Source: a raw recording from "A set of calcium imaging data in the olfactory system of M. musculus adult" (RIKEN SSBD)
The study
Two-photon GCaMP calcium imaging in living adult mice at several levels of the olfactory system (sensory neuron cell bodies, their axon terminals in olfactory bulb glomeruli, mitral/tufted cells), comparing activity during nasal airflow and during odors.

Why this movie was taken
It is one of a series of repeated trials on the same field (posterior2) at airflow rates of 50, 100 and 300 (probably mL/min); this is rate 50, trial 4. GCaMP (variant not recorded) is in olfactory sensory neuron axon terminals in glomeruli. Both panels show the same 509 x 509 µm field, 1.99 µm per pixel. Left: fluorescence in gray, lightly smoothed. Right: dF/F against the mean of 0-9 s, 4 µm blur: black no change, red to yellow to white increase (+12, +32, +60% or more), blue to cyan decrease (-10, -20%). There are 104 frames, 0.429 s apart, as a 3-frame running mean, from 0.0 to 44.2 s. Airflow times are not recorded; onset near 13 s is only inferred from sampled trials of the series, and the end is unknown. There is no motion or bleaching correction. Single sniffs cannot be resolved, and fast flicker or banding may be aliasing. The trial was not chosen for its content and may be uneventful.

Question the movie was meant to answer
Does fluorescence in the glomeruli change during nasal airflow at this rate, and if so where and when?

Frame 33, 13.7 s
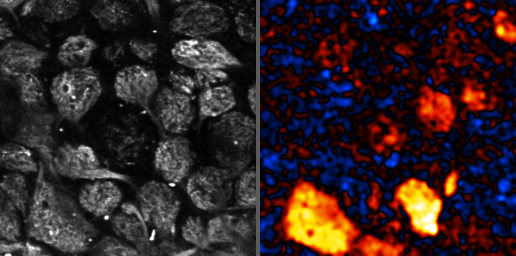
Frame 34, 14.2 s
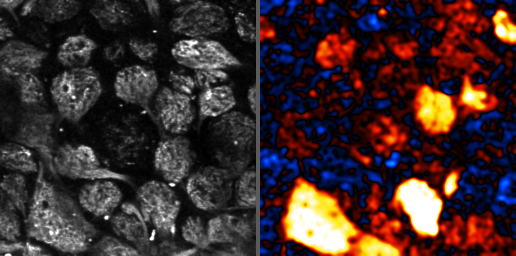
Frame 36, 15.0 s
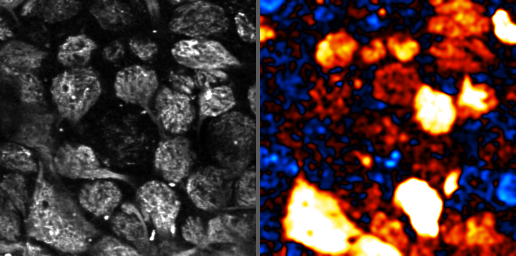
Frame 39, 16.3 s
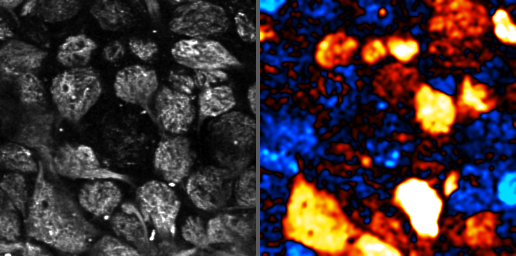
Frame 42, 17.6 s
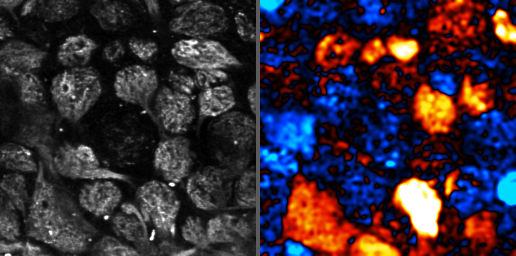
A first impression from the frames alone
One glomerulus is suppressed during the probable flow period, then rises strongly after about 24 s. Seen: terminals of this glomerulus sit below rest from about 15-16 s to 23.6 s. They turn to a patchy rise by 24.9 s, fill by 26.2 s, stay near their peak at about 28-31 s and drain slowly to 44.2 s. The rise stops at a sharp border while the touching hazy patch is still below rest, so movement or restored optics cannot easily explain it. Earlier notes report the same sequence in other trials at this rate and at 100, but only a return to rest in the 300 trial despite an equal dip. Inference: a true off response, a rebound of sensory neurons from receptor-level suppression, or a late stimulus such as a change in breathing or trace odor when flow stops. Loss of the overshoot at the highest rate is hard to explain by simple release from suppression.

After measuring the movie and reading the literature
Nose glomerulus dims in airflow, brightens afterwards
In four of six trials, the nerve endings of one smell-receptor group dim by about a fifth or less during probable air flow through a mouse's nose and then brighten to 37-55% above rest, but in two faster-flow trials, where the same endings were already bright, they only return to rest.

The tests that would settle cause cannot be run: there are no flow or breathing traces, no change of flow duration, no scrubbed-air control and no trial order. What follows is one glomerulus in one field, over six trials.

When probable airflow starts near 13 s, most of this field either lights up or falls below rest. One small glomerulus at the left edge does two things. Its sensory-neuron terminals fall to 21% below rest by 20-23 s, begin climbing at about 24.4 s, stand 50% above rest at 27-31 s, and drain to +10% by the end. The dip occurs in six of six trials and the overshoot in four: all three at rate 50 and the one at rate 100, but neither at rate 300. Movement is a fraction of a pixel and shared with neighbours, moved masks agree, and running-mean smoothing is far too short to make it. The observation is confirmed.

Of 12 suppressed regions found automatically, only the one holding this glomerulus overshoots; the other 11 reach at most +5%, even where they dip more deeply. That speaks against a general rebound, though a patch just below the target does overshoot mildly (up to +13%).

The first reader took the missing overshoot at 300 as an effect of flow rate. Absolute brightness offers another reading. The glomerulus rests at 49-59 gray at rate 50, 75 at 100, and 94-104 at 300, and sits at 73-103 after flow in all trials. At 300 it begins near where the others end, and in two of three trials the extra resting light has the fine texture of the overshoot. This remains unproven. Across six trials the overshoot falls as resting level rises (r = -0.90), but that is two clusters; within rate 50 the trend is the reverse. A focal change could add to the resting difference, and the rebound at 300 is also smaller and later. Rate and resting state are confounded.

An excited glomerulus changes its decline at 23.2-23.6 s in every trial, suggesting flow stops there, but a second method was less consistent. I favour an extra drive at flow end, from returning odor, pressure or breathing, at about even odds.

The nearest paper opened, PMC6768483, reports sensory glomeruli that respond when vacuum returns after odor and ties this to pressure. Off responses with rebound are published in output cells (PMC13066794). A dip then overshoot in one sensory glomerulus after airflow without added odor was not found, but the likely source, Iwata et al. 2017, could not be opened.

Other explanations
1. Rebound from receptor-level suppression (about 20-25%). For: the dip precedes the rise and 80% of target pixels both dip and overshoot in 50_4. Against: none of 11 other suppressed regions overshoots beyond +5%, including ones dipping 26-34% (top-left) and, by hand ROI, 38-44% (right edge). Weakening that: other receptor types may differ, and the region below the target mildly overshoots.
2. Late odor or breathing event unrelated to flow end (about 20%). Timing repeats in all trials, which also fits a fixed valve protocol. Not excluded.
3. True effect of flow rate as the reason for the 300 result (about 35%, independent of 1 and 2). For: absolute rebound is 19-22 gray at 300 against 29-44, and starts about 1-1.5 s later; within rate 50 resting level does not reduce the overshoot. Against: the terminals were already at the post-flow level before flow began. Fully confounded.
4. Motion, focus, bleaching or display artefact (under 5% for the overshoot). Against: shifts at most 0.3 px, shared with neighbours; bounded by one glomerulus; four trials. For the resting difference at 300 a focal change is a live rival: the 300 fields match 50_4 less well (global r 0.89, 0.94), another glomerulus also rises from 47-53 to 82 and 69, and some fall.

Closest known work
NEAREST: PMC6768483 (passages opened): mouse sensory-neuron glomeruli (OMP-GCaMP6f); some lateral-bulb glomeruli respond after odor when vacuum comes back on, and clean-air tests link this to pressure change; dorsal glomeruli did not show it and showed mild suppression. Same: sensory input, response at the end of a stimulus, flow or pressure as a cause. Differs, and left as possibly new: a dip followed by an overshoot in the same sensory glomerulus around nasal airflow without added odor.
PMC13066794 (passages opened): inverted OFF responses after odor, including rebound after suppression, but in mitral/tufted dendrites; authors argue sensory-neuron inhibition is unlikely to be the sole cause. Differs: output cells, odor.
PMC7335155 (passages opened): inhibitory odor responses in sensory-neuron glomeruli; no off response in passages read.
PMC13116878 (passages opened): resting glomerular activity depends on nasal airflow and slightly on ambient odor; cites airflow responses in about half of glomeruli.
PMC6597857 (passages opened): small post-odor transients assigned to incomplete odor clearance; supports a residual-odor rival.
PMC9352350 and PMC11021479 (passages opened): nothing on a sensory off response in passages read.
PMC3027679 (abstract only): nasal flow rate reshapes bulb odor responses in rat.
Inagaki et al. 2020 Cell Rep: citation only, not opened.

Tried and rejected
Motion and mask placement as cause of the overshoot. Clipping as cause of an upper level. Three-frame averaging: it smears about one frame (0.43 s) each way and gives lag-1 noise correlation of 0.53-0.81 but cannot make a rise lasting over 10 s. dF/F normalisation: absolute gray shows the same dip and rise, but dividing by a changing baseline does shrink the 300 percentages. Neighbour or out-of-plane light: the border is sharp and the touching hazy patch stays down; axial movement was not measurable directly. Global baseline or laser change: bottom excited glomerulus stays at 29-32 gray, right edge falls from 65 to 49. A fixed upper level near 90-105 gray: withdrawn, 50_2 peaks at 73. Separate axon populations for dip and rise: correlation signs changed with the baseline used, not claimed. Resting climb over the session: order not recorded. Movies 50_1 and 100_1 not opened (limit of five).

